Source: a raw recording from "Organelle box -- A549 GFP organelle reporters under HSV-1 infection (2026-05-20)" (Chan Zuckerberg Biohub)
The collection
Live A549 human lung adenocarcinoma cells, each well carrying one of eight GFP-tagged organelle markers, are left uninfected or infected with mCherry-tagged herpes simplex virus 1 (HSV-1) at MOI 3 and filmed on a spinning-disk confocal.
This movie: one field of infected well B5, one of 16 filmed there with this marker; nine uninfected fields come from well A5. Fields of one well may overlap and are not independent replicates. Top left: GFP-tagged RPL36, a ribosome marker, as a maximum projection that may not span the cells' whole depth. Top right: label-free phase, one plane. Bottom left: the virus's mCherry, which fills infected cells, one plane. Bottom right: Hoechst (DNA), one plane. There are 8 frames, at 0, 3, 6, 9, 12, 15, 18 and 21 h after virus was added; 0.349 µm per pixel. Cells can move, divide or detach unseen between frames. Fluorescence is reduced in size and shown with gamma 0.7 and fixed contrast; the brightest parts can saturate. Bleaching, drift and focus are not corrected. The field was not chosen for what it shows.

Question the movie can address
What, if anything, happens to the ribosome marker, the nuclei, the cells and the viral mCherry signal over 21 h after virus is added?

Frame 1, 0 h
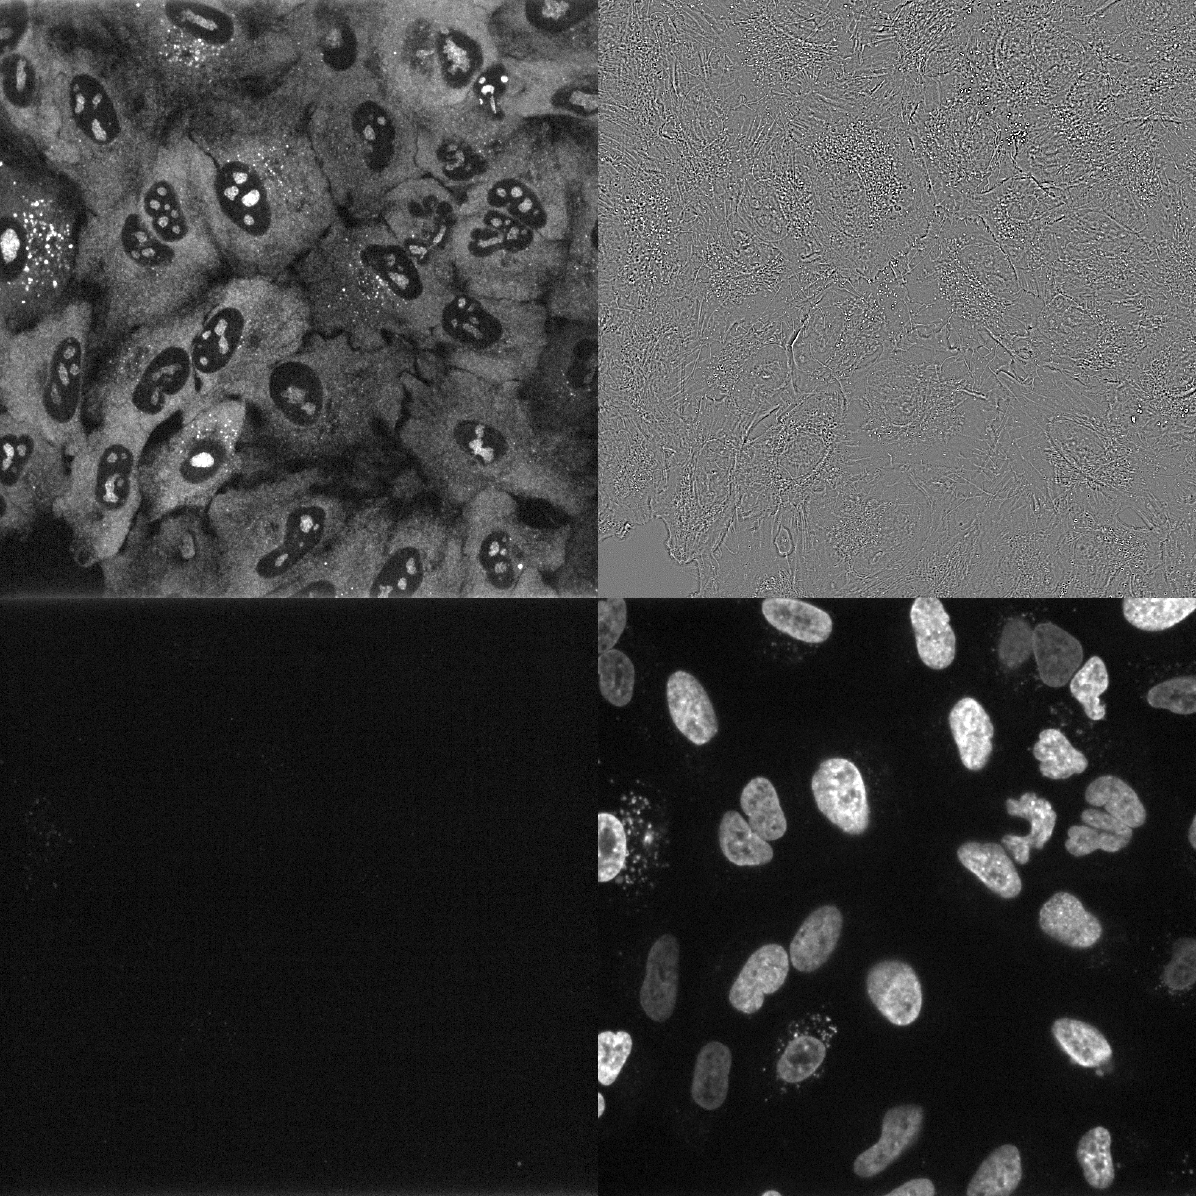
These A549 cells are running normal ribosome production, and the experiment asks what HSV-1 does to it. RPL36 belongs to the large ribosomal subunit: it is made in the cytoplasm, imported into the nucleus, built into pre-60S particles in nucleoli, then exported to translate. GFP-RPL36 shows both ends of that route, filling the cytoplasm and lighting one to several compact nucleoli per nucleus, while the nucleoplasm between them stays dark, as expected if subunits pass through it quickly.

The cells form a flat, nearly confluent sheet with a gap at one corner. Hoechst shows mostly smooth oval nuclei with textured chromatin, plus some lobed, folded or paired ones; these irregularities are present at time zero, so they cannot be later effects of infection. A few cells carry perinuclear puncta in both the GFP and Hoechst channels, and several of these cells show them faintly in mCherry too, so they are probably autofluorescent lysosomes rather than ribosome clusters.

No cell is filled with viral mCherry, as expected before the virus has expressed its genes. In other work, HSV-1 replicates in the nucleus, displaces chromatin, remodels nucleoli and degrades host mRNA while using host ribosomes. At MOI 3, most cells should receive virus, though entry is not visible here.

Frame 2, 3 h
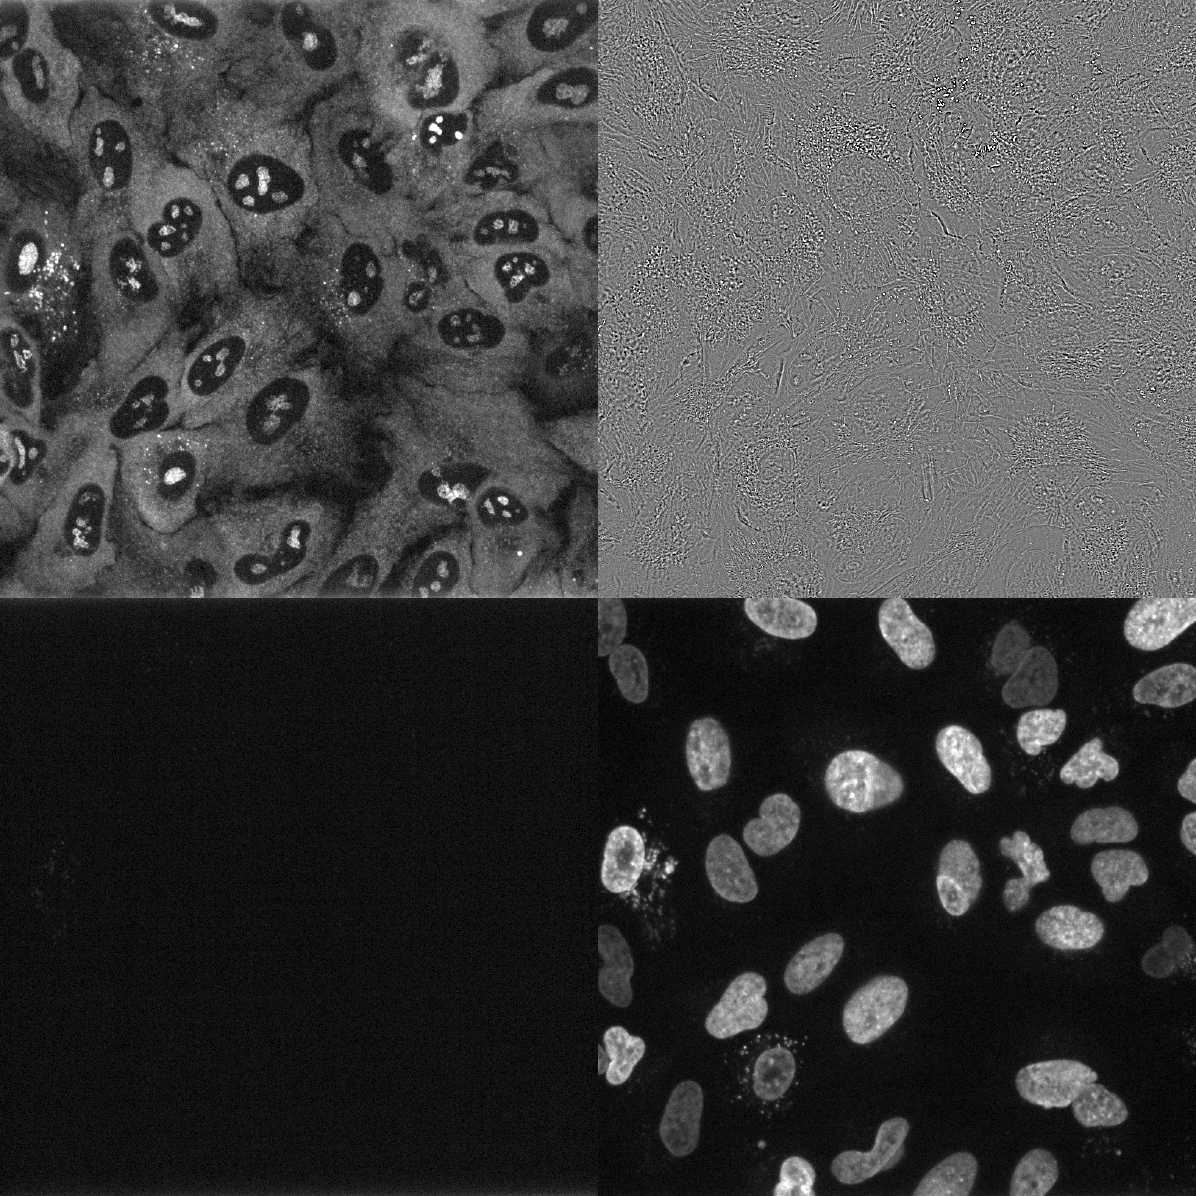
Three hours in, the cells are still making ribosomes and moving normally, with no visible sign of viral takeover. GFP-RPL36 still marks compact nucleoli within a dark nucleoplasm and fills the cytoplasm at a similar level, so pre-60S assembly sites are intact and the existing ribosome pool shows no obvious loss. Because ribosomes are long-lived, this cytoplasmic pool would hide an early drop in new production.

No cell has filled with mCherry. In other work HSV-1 immediate-early and early genes are already active by about 3 h, so infection may be under way before enough reporter has accumulated; the frames cannot tell this from cells that received no productive virus.

The sheet remains motile: cells have spread into the corner gap, and several nuclei have shifted, rotated or separated from neighbours. One nucleus now shows a rounded, Hoechst-rimmed pocket, probably a fold or a nucleolar boundary. A lone example is too little to call a viral replication compartment.

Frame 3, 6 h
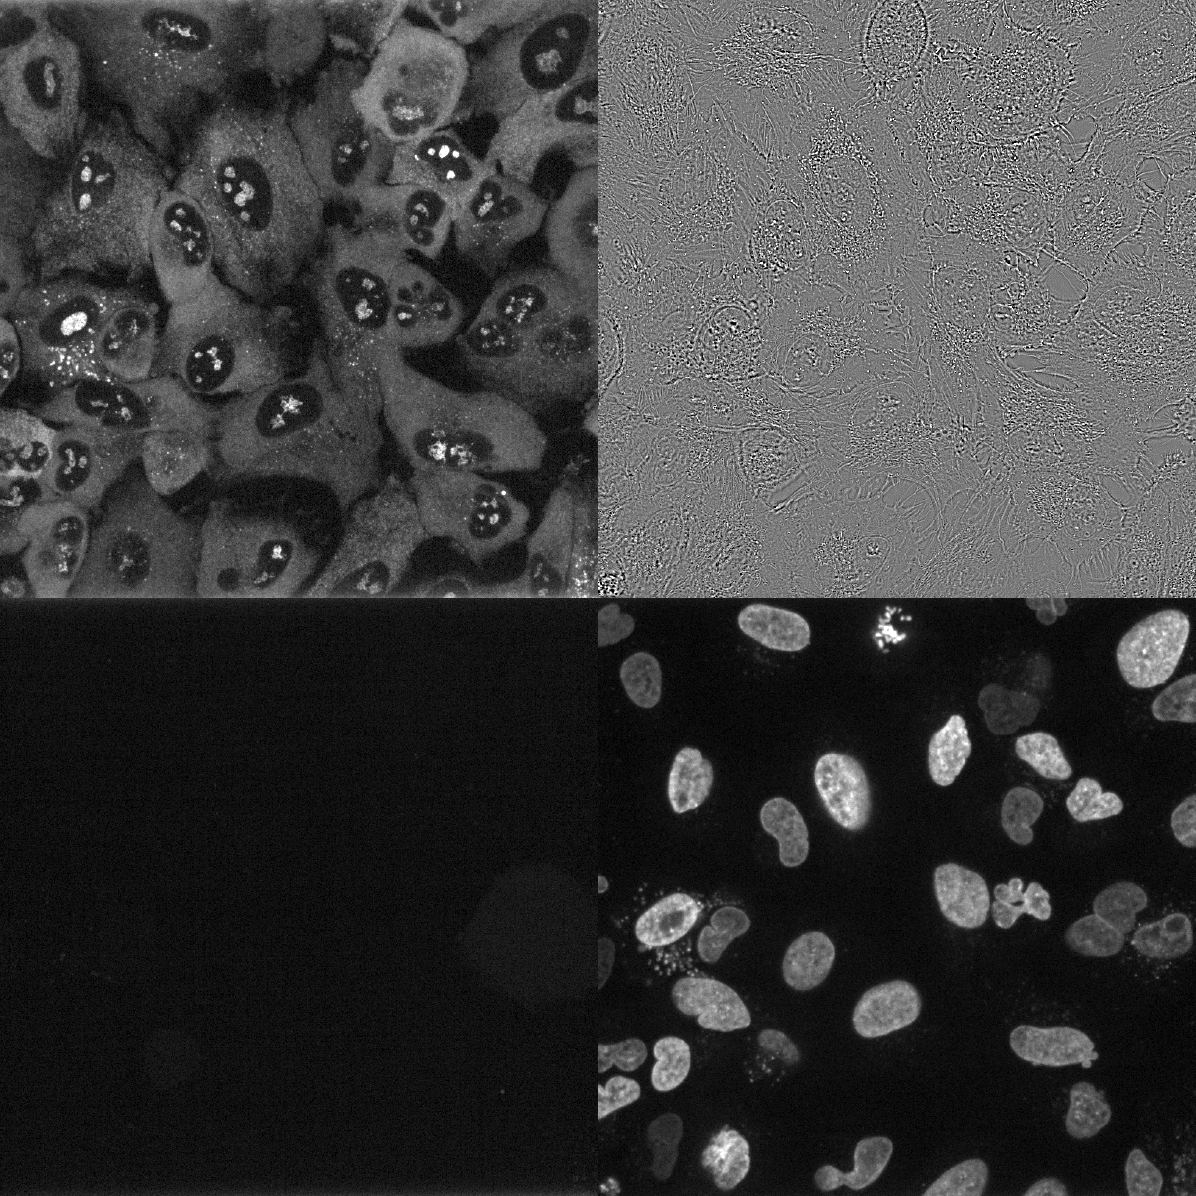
The first cells are probably now expressing the virus: mCherry faintly fills at least two cell-shaped areas, barely above background, one of them a large cell or cluster with several nuclei. Two nuclei there keep bright GFP-RPL36 nucleoli, broken into several clumps, while the third holds only scattered specks and Hoechst outlines a round empty pocket inside it. That pocket could be an early replication compartment, but it could also be a fold. Nucleoli in most other cells stay compact.

The sheet is loosening. Cells that overlapped broadly at 3 h now have sharper borders, with open gaps and thin retraction fibres between them. Uninfected fields close their gaps over the same hours, so this is not the normal behaviour of these cells. In other work HSV-1 weakens adhesion and remodels the cytoskeleton; the change extends beyond the visibly mCherry-positive cells, so infection not yet reported by mCherry, or the inoculum or well, could drive it.

One rounded cell has bright, clumped chromatin and diffuse GFP without nucleoli, probably prometaphase, when nucleoli disassemble; fragmentation in a dying cell is less likely. Another nucleus with coarse condensed chromatin and a weak nucleolus may be entering mitosis. The pocket seen at 3 h appears gone, favouring a transient fold there.

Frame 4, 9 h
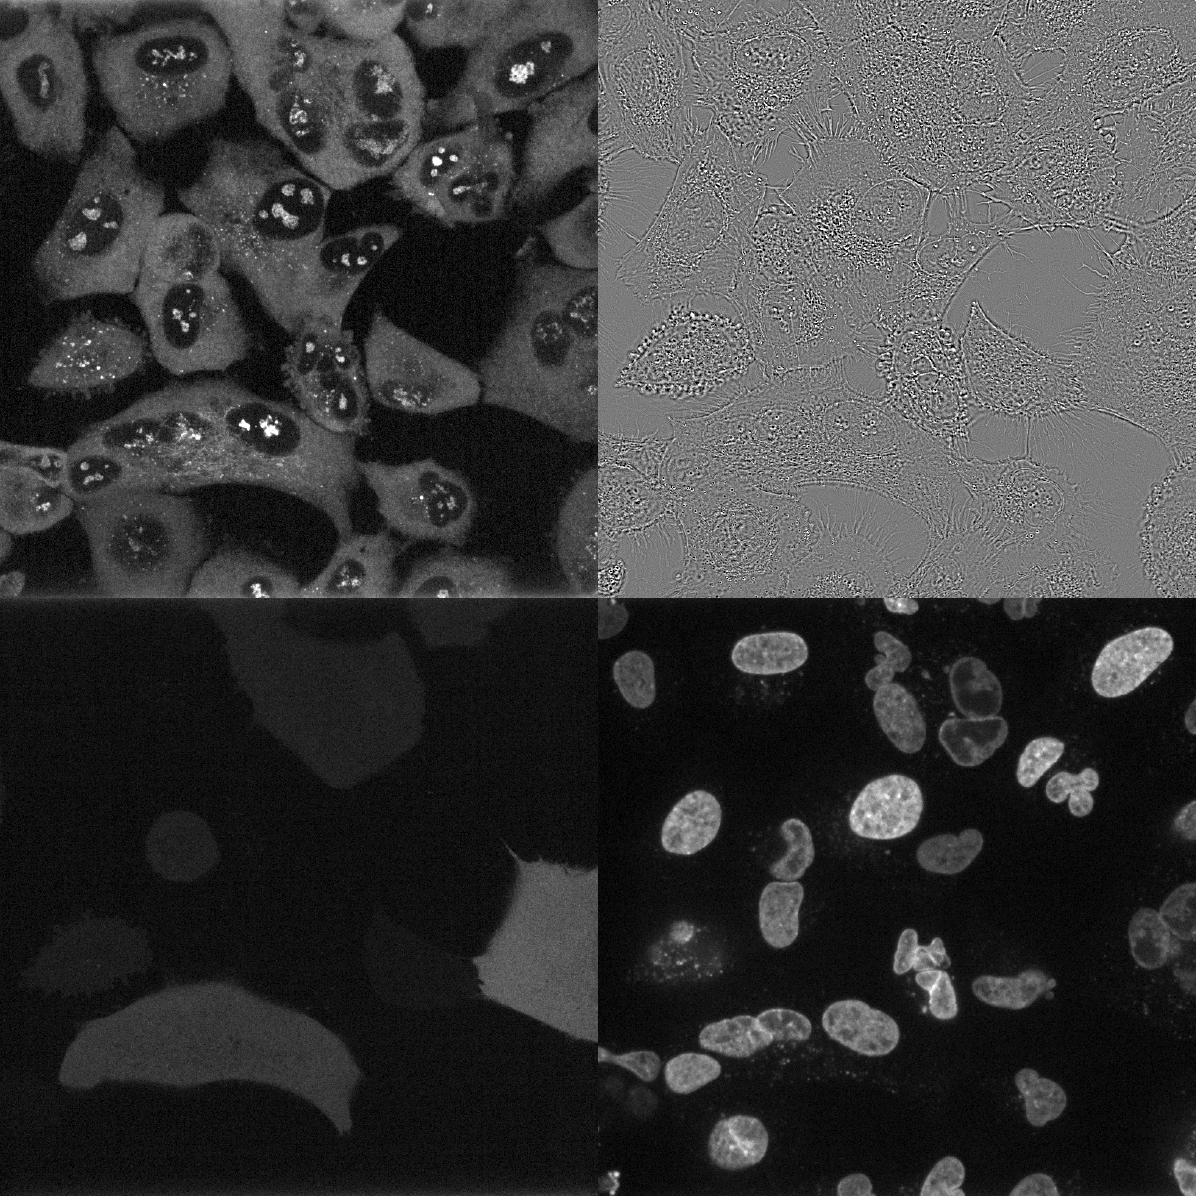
HSV-1 gene expression is now unmistakable in part of the sheet but out of step between cells. The multinucleate cell that was barely mCherry-positive at 6 h has brightened more than tenfold above background, an elongated multinucleate cell fills clearly, and several others are faint.

Two nuclei in a weakly positive multinucleate cell now have hollow interiors, with Hoechst confined to the rim and a few strands, and nuclei in the brightest cell also hold cavities. These are probably viral replication compartments pushing chromatin aside, and more convincing than the 3 h pocket. In the brightest cell, and in at least one hollow nucleus of the weaker one, GFP-RPL36 looks spread and granular, while many other nuclei keep compact nucleoli, so nucleolar change differs from nucleus to nucleus. Cytoplasmic GFP persists.

In the elongated cell, one even mCherry fill surrounds several nuclei where separate cells lay at 6 h, suggesting virus-driven fusion, though overlap is possible.

Retraction has opened gaps across about a quarter of the field, including around mCherry-negative cells, and a few cells bleb at their edges. Uninfected fields are still closing theirs, so infection or its inoculum is the likely cause, acting before or without visible mCherry. The coarse nucleus suspected of entering mitosis still appears as a single nucleus with weak, scattered nucleolar GFP, weakening that reading.

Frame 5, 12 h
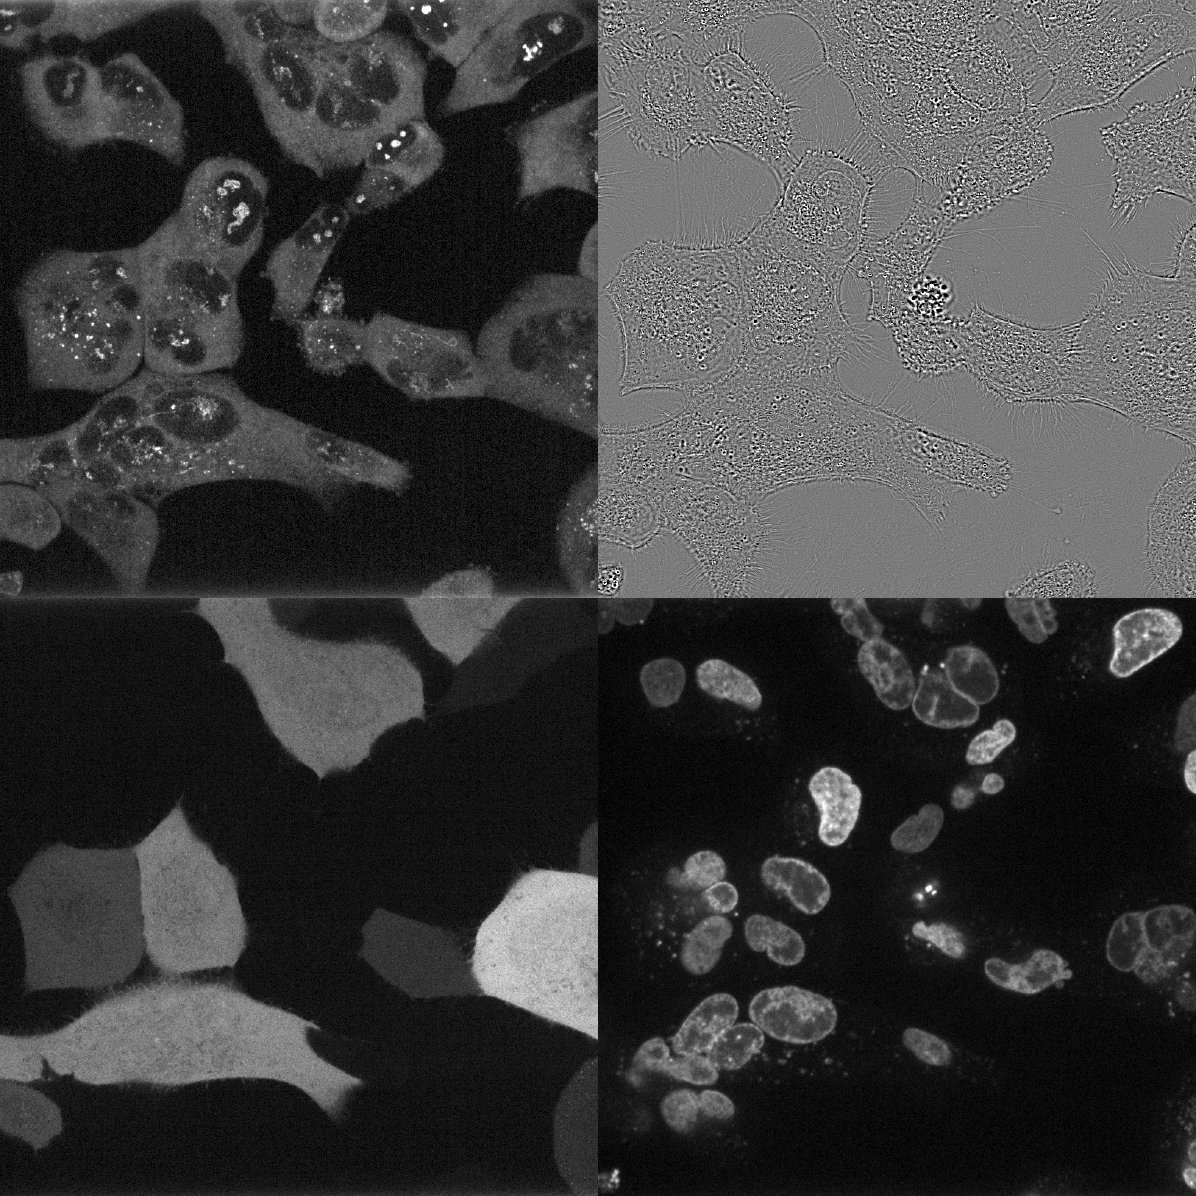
HSV-1 expression is accelerating and spreading: every cell positive at 9 h that I can follow is brighter, the multinucleate cell at the field edge leads at about three times its 9 h level, and others have newly filled. Strongly positive cells often have Hoechst pushed to the rim and into strands, as expected if replication compartments occupy the interior. Nucleolar change follows the reporter only loosely. GFP-RPL36 nucleoli are faint, granular or displaced in most strongly positive cells, but one positive cell still has bright ones, and mCherry-negative nuclei are mixed, some bright and compact, others already weak. Ribosome assembly is probably disrupted as infection advances, perhaps before the reporter shows it, yet cytoplasmic GFP persists, so existing ribosomes largely remain.

Fusion gains support. A rounded positive cell and its mCherry-negative neighbour at 9 h now appear as one evenly filled cell with two nuclei. The dimmer cell beside it, also multinucleate, keeps a sharp border and so has not merged with it.

One mCherry-negative cell has shrunk to a granular cluster with condensed Hoechst fragments, probably apoptotic; whether infection caused this is unclear. Gaps have widened further around both positive and negative cells.

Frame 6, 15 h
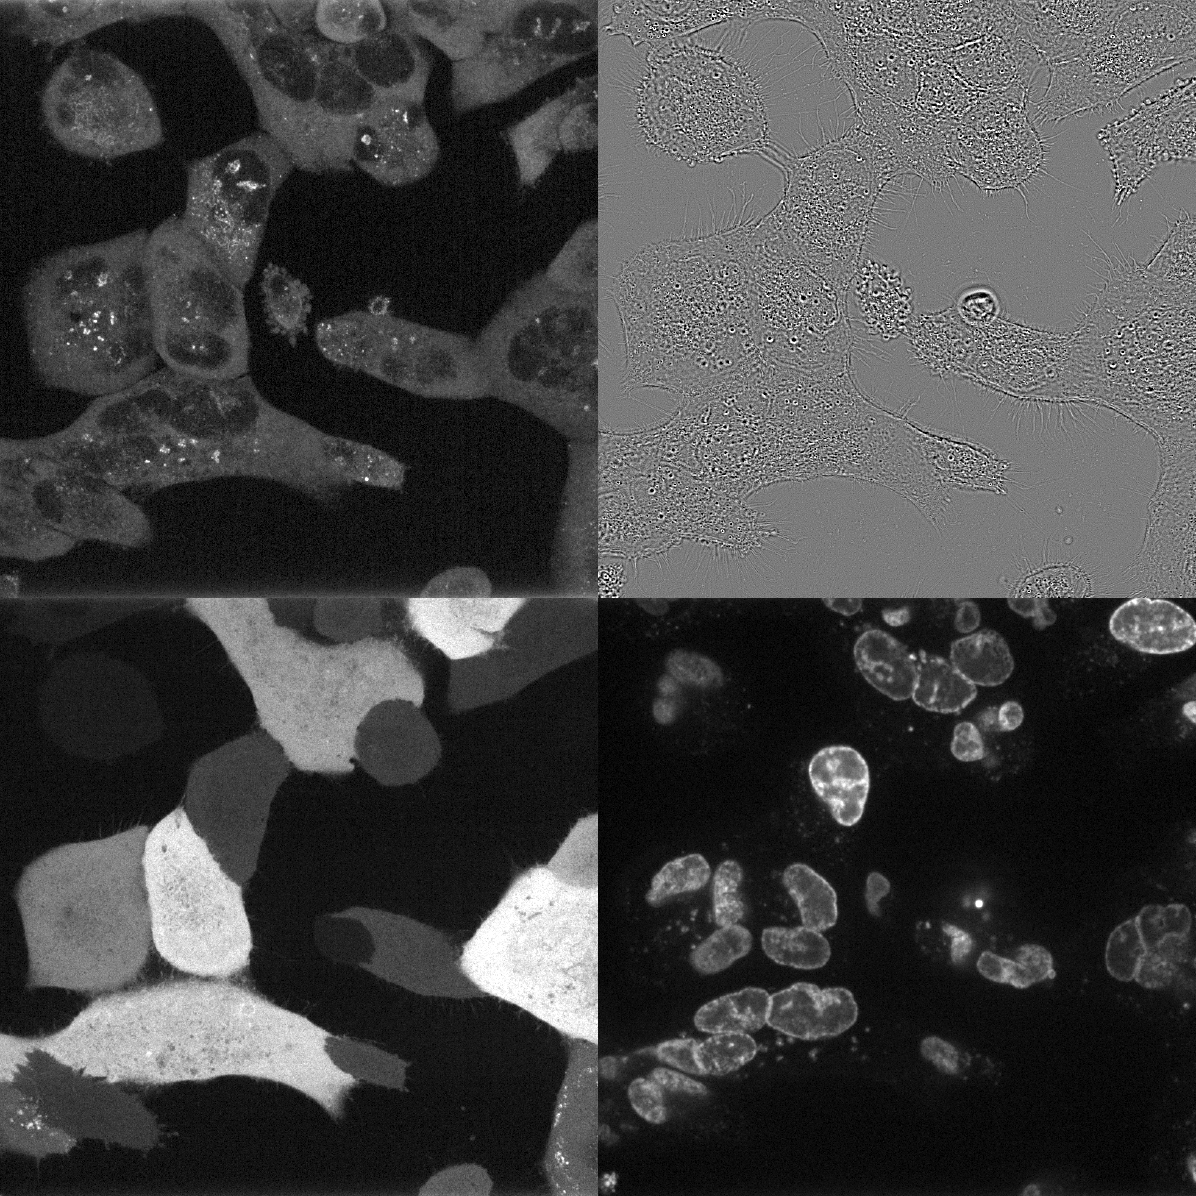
HSV-1 expression has entered a second wave. Cells positive at 12 h are brighter, only the brightest starting to reach the recording limit, and many of their negative neighbours now carry dim mCherry. These may be late starters or cells infected by new virus; the frames cannot separate the two. Sharp intensity steps persist where dim cells touch bright ones, so contact does not generally lead to fusion and cytoplasmic mixing.

Nuclear remodelling reaches even dimly positive cells. The cell above the bright binucleate one had large nucleoli and textured chromatin at 12 h; its Hoechst now outlines cavities and a cross-strand, and its nucleolar GFP-RPL36 is somewhat weaker and broken up. In the upper syncytium, nuclei are dark with little nucleolar signal. Ribosome assembly is probably failing, while cytoplasmic GFP persists.

The apoptotic cluster is now a rounded remnant with one condensed Hoechst dot. A nearby mCherry-negative spindle-shaped cell has probably contracted to a blebbing body with a small nucleus; its Hoechst is not condensed, so it may be dying or only blebbing. The upper-left pair now looks like one rounded cell, by fusion or overlap.

